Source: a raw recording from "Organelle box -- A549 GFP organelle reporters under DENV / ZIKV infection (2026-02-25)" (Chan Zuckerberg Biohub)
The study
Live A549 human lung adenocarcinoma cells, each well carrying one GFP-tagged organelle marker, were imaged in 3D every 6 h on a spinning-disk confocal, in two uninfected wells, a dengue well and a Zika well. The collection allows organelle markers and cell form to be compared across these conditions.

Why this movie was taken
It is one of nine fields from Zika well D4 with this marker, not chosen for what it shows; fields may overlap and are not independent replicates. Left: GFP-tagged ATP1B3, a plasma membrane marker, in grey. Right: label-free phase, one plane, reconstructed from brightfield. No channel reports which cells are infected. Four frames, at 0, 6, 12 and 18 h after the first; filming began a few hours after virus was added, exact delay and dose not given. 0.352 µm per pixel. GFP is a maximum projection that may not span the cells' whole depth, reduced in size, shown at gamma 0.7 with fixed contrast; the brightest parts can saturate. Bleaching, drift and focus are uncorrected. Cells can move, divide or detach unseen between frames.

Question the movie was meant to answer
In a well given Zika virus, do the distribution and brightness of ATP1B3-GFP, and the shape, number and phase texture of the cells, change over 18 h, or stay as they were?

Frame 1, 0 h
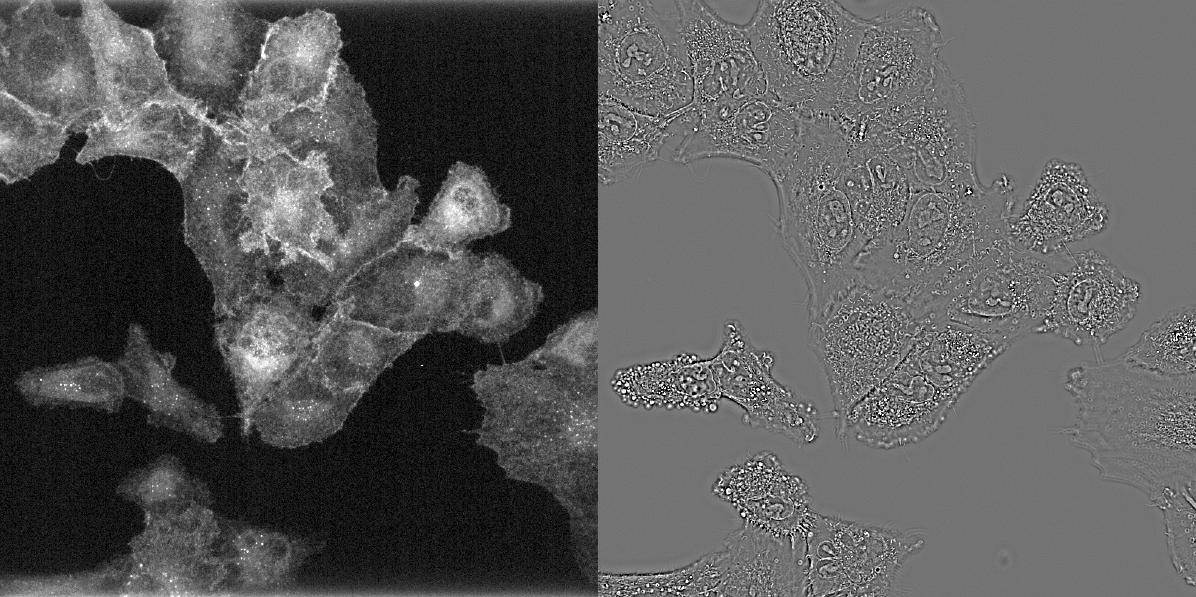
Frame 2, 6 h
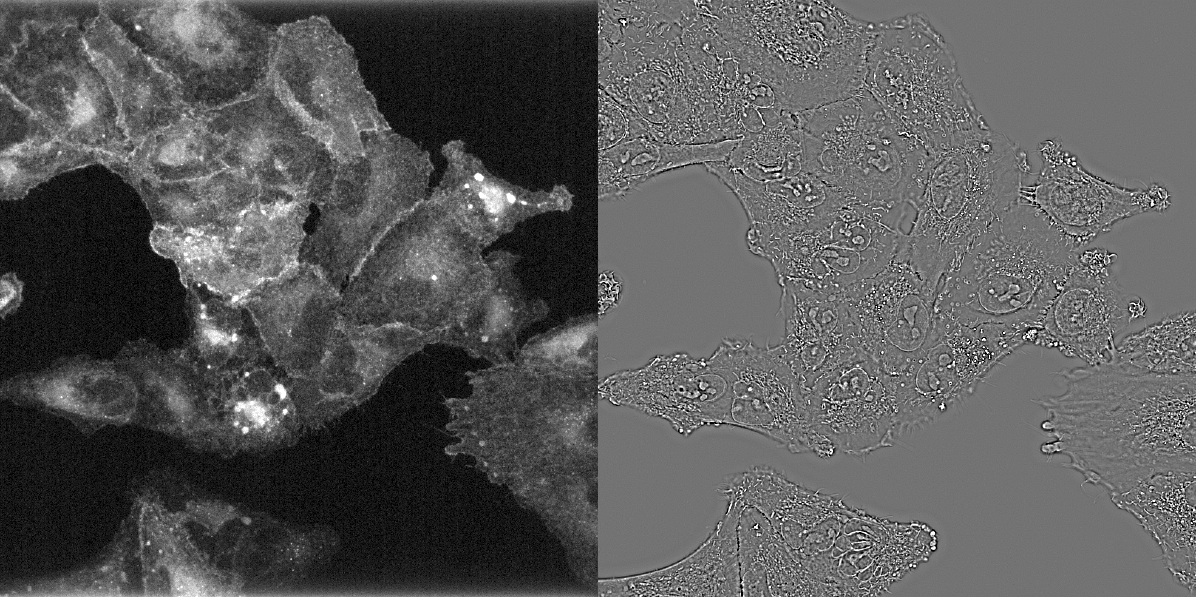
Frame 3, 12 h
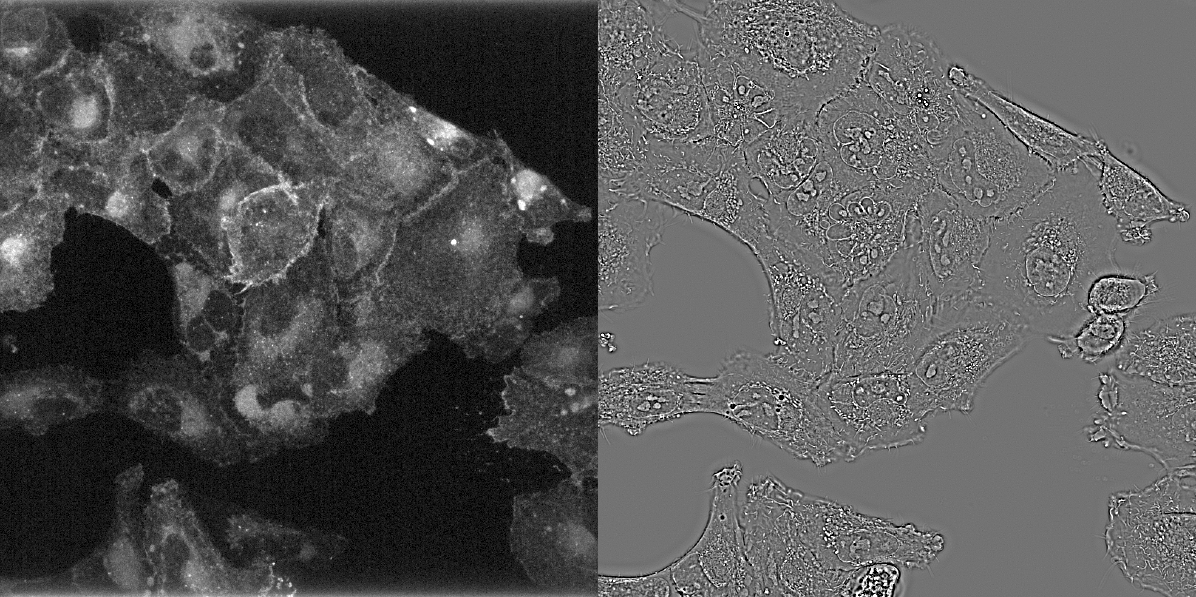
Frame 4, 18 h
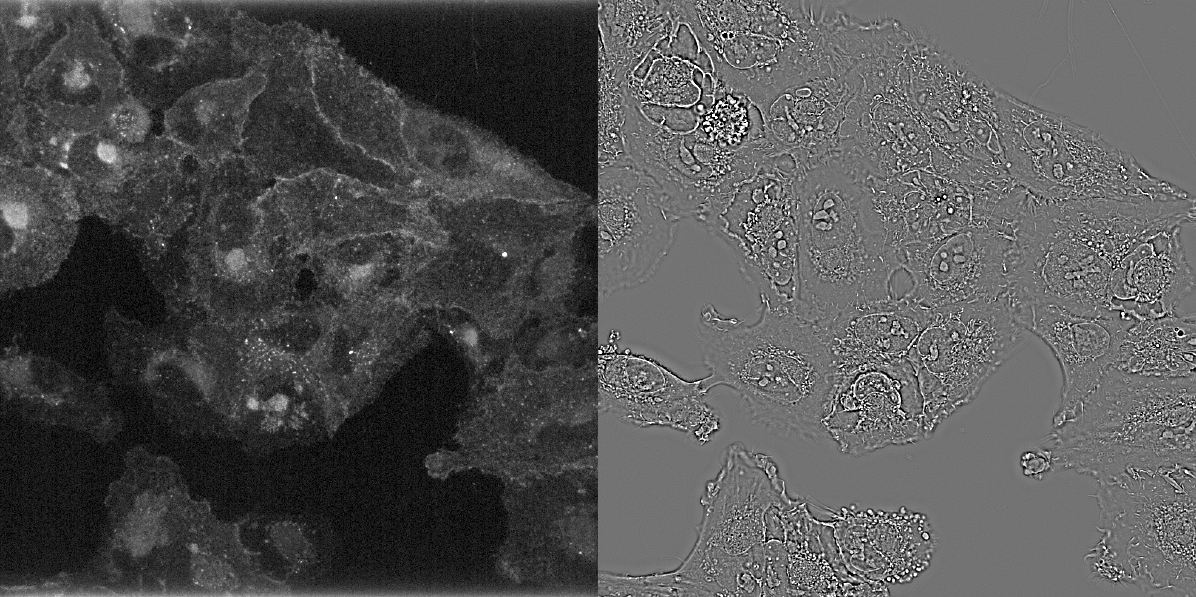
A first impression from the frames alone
Rounded textured region enclosed by curved lobes, with the ATP1B3 pool in its centre. Seen: phase shows a round, fine-textured area ringed by smooth curved lobes, and the GFP pool falls inside it. At the lower tip the curved lobe holds nucleolus-like bodies, supporting a bent nucleus. In the upper-left cell the lobes have very sharp edges and no clear identity, and GFP does not outline them. Known: Zika can bend the nucleus around packed ER and can cause ER-derived vacuoles. Inference: two structures, nuclear lobes and vacuoles, may both be present; the missing ATP1B3 rim argues weakly against vacuoles made from surface membrane.

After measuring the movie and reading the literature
Nucleus bends around a compact ATP1B3-rich body
In one Zika-exposed well, some lung cells carry a compact, often grainy, ATP1B3-rich body beside or pressed into the nucleus, resembling the known Zika replication compartment, and one cell also has a ring of smooth lobes of unknown identity; no marker shows which cells are infected.

What is missing comes first: nothing here marks infection, DNA, ER or depth, and all Zika fields share one well. Cause and identity are therefore untested. What can be tested is whether the shapes are there and where they recur.

At the lower tip the reading mostly holds. At 12 h a nucleus with nucleolus-like bodies is concave on one side and ATP1B3-GFP fits the notch; at 18 h a thick-edged arc caps a grainy body, with the pool about four times brighter than the cap (97 against 24). At 12 h it is an indentation, and a brighter GFP lobe lies outside the notch.

In the upper-left cell the parts probably need reassigning. The sharp-edged body holds the GFP pool (106) and a dark crescent (27) that I infer to be the bent nucleus. The smooth lobes outside carry 37-44, like cytoplasm (36), so they are unlikely to be nuclear. Vacuoles or swollen ER are my first choice at somewhat under even odds; overlapping or retracting cells remain possible. This full ring was seen at 1 of 48 scored peaks.

I scored the eight strongest interior GFP peaks of each movie at 18 h with labels hidden. A compact body in or against a bent nucleus, or in a round grainy area, was found at 11 of 24 Zika peaks (10 cells), 1 of 8 dengue and 0 of 16 uninfected. Seven Zika positives had been seen before; without them it is 4 of 17, 1 of 8 and 0 of 16, a small difference. One Zika field scored no better than dengue (1 of 8 each). Simple peak counts separate at a high threshold but barely at a low one, and overlap at 0 h. The pattern is more frequent in the Zika fields opened, without being shown to be caused by Zika.

Projection can place GFP over or under a nucleus and make it look enclosed, and the phase is one plane. It is unlikely to create the notch itself, which phase shows separately. Frames 6 h apart do not prove cell identity.

No paper comes with the record. The nearest opened paper reports that Zika's viroplasm typically bends the nucleus into a bean shape by 24 h, with a Golgi centre nearby; clustering on one side of the nucleus is known in A549, and bloated, vacuole-like ER from electron microscopy. What is left is ATP1B3's place there in live A549, and one unexplained ring of lobes. ATP1B3 in transit through ER and Golgi, gathered with them, would suffice; this is inference. The archive's virtual nuclear channel is a cheap first test.

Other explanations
1. Ordinary Golgi beside a naturally indented nucleus. For: uninfected cells have diffuse perinuclear GFP, and one uninfected peak was uncertain. Against: 0 of 16 uninfected peaks positive; but several of those peaks were cell borders, so fewer true pools were scored there. About 0.2.
2. General stress or dying cells rather than virus. For: rounded cells and debris occur in Zika and dengue fields. Not testable without markers; about 0.1.
Upper-left lobes only:
3. Vacuoles or swollen ER. For: closed, smooth, sharp compartments; similar partial ones in both other Zika fields. Against: lobes are not GFP-dark (37-44 against 36 cytoplasm), although membrane above and below could explain this. About 0.45.
4. Folds, overlaps or retraction of cells. For: a dense grainy cell or debris is alongside, and GFP lines seem to follow part of the outer outline. About 0.25.
5. Lobes of a multilobed nucleus. Against: no nucleolus-like bodies and GFP above the dark crescent (27). About 0.15.
6. Focus or reconstruction exaggerating edges. For: phase SD rises in this field (25.2 to 32.0) and another Zika field (25.9 to 33.7), not the third (24.3 to 23.1). Neighbouring nuclei look ordinary. About 0.1.

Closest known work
NEAREST: PMC8699624 (opened, passages). Zika in SNB19 astrocytoma cells: compact toroidal or spherical viroplasm in 79% of infected cells at 24 h, nucleus typically 'bean-like', Golgi MTOC close by; dengue slower (48 h). Same: compact body with concave nucleus. Differs: another cell line, stained, ATP1B3 not seen in passages read. Left as new: ATP1B3 location in live A549, and the lobe ring in one cell.
PMC13288479 (opened, passages): West Nile and Zika replication vesicles cluster on one side of the nucleus in A549.
PMC13517270 (opened, passages): Zika replication compartment recruits ER and Golgi; NS3 alone makes a similar structure.
PMC7708840 (opened, passages): crescent of dense tubular ER in Zika-infected U87.
PMC8435300 (opened, passages): viral factories, one type with bloated, vacuole-like ER; nearest to the lobes.
PMC9555206 (opened, passages): vacuoles in Zika-infected neural progenitors; cites Monel 2017 (PMC5470047, not available).
PMC7381349 (opened): only a passage on mitochondria was returned, no help here.
PMC7363852 (abstract only): Na,K-ATPase inhibitors block Zika.

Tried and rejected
A strong-edge detector for the lobes missed the upper-left lobes visible by eye and picked up a thin cell edge in an uninfected field, so its counts show nothing. Raw compact-peak counts depend on the threshold and include vesicles, edges and debris, so they were replaced by the label-hidden scoring. That scoring missed the GFP disc in the second Zika field, which was not among its top eight peaks, and is not per cell. A ring-shaped nucleus around that disc was considered: the dark ring is uneven (29 to 62 by sector) and phase shows smooth compartments in part of it, so it is undecided. A check gave no output; checks stopped before one uninfected field, measured in a check. Phase at 0-6 h in dengue and uninfected fields showed no obvious full lobe ring at overview scale.

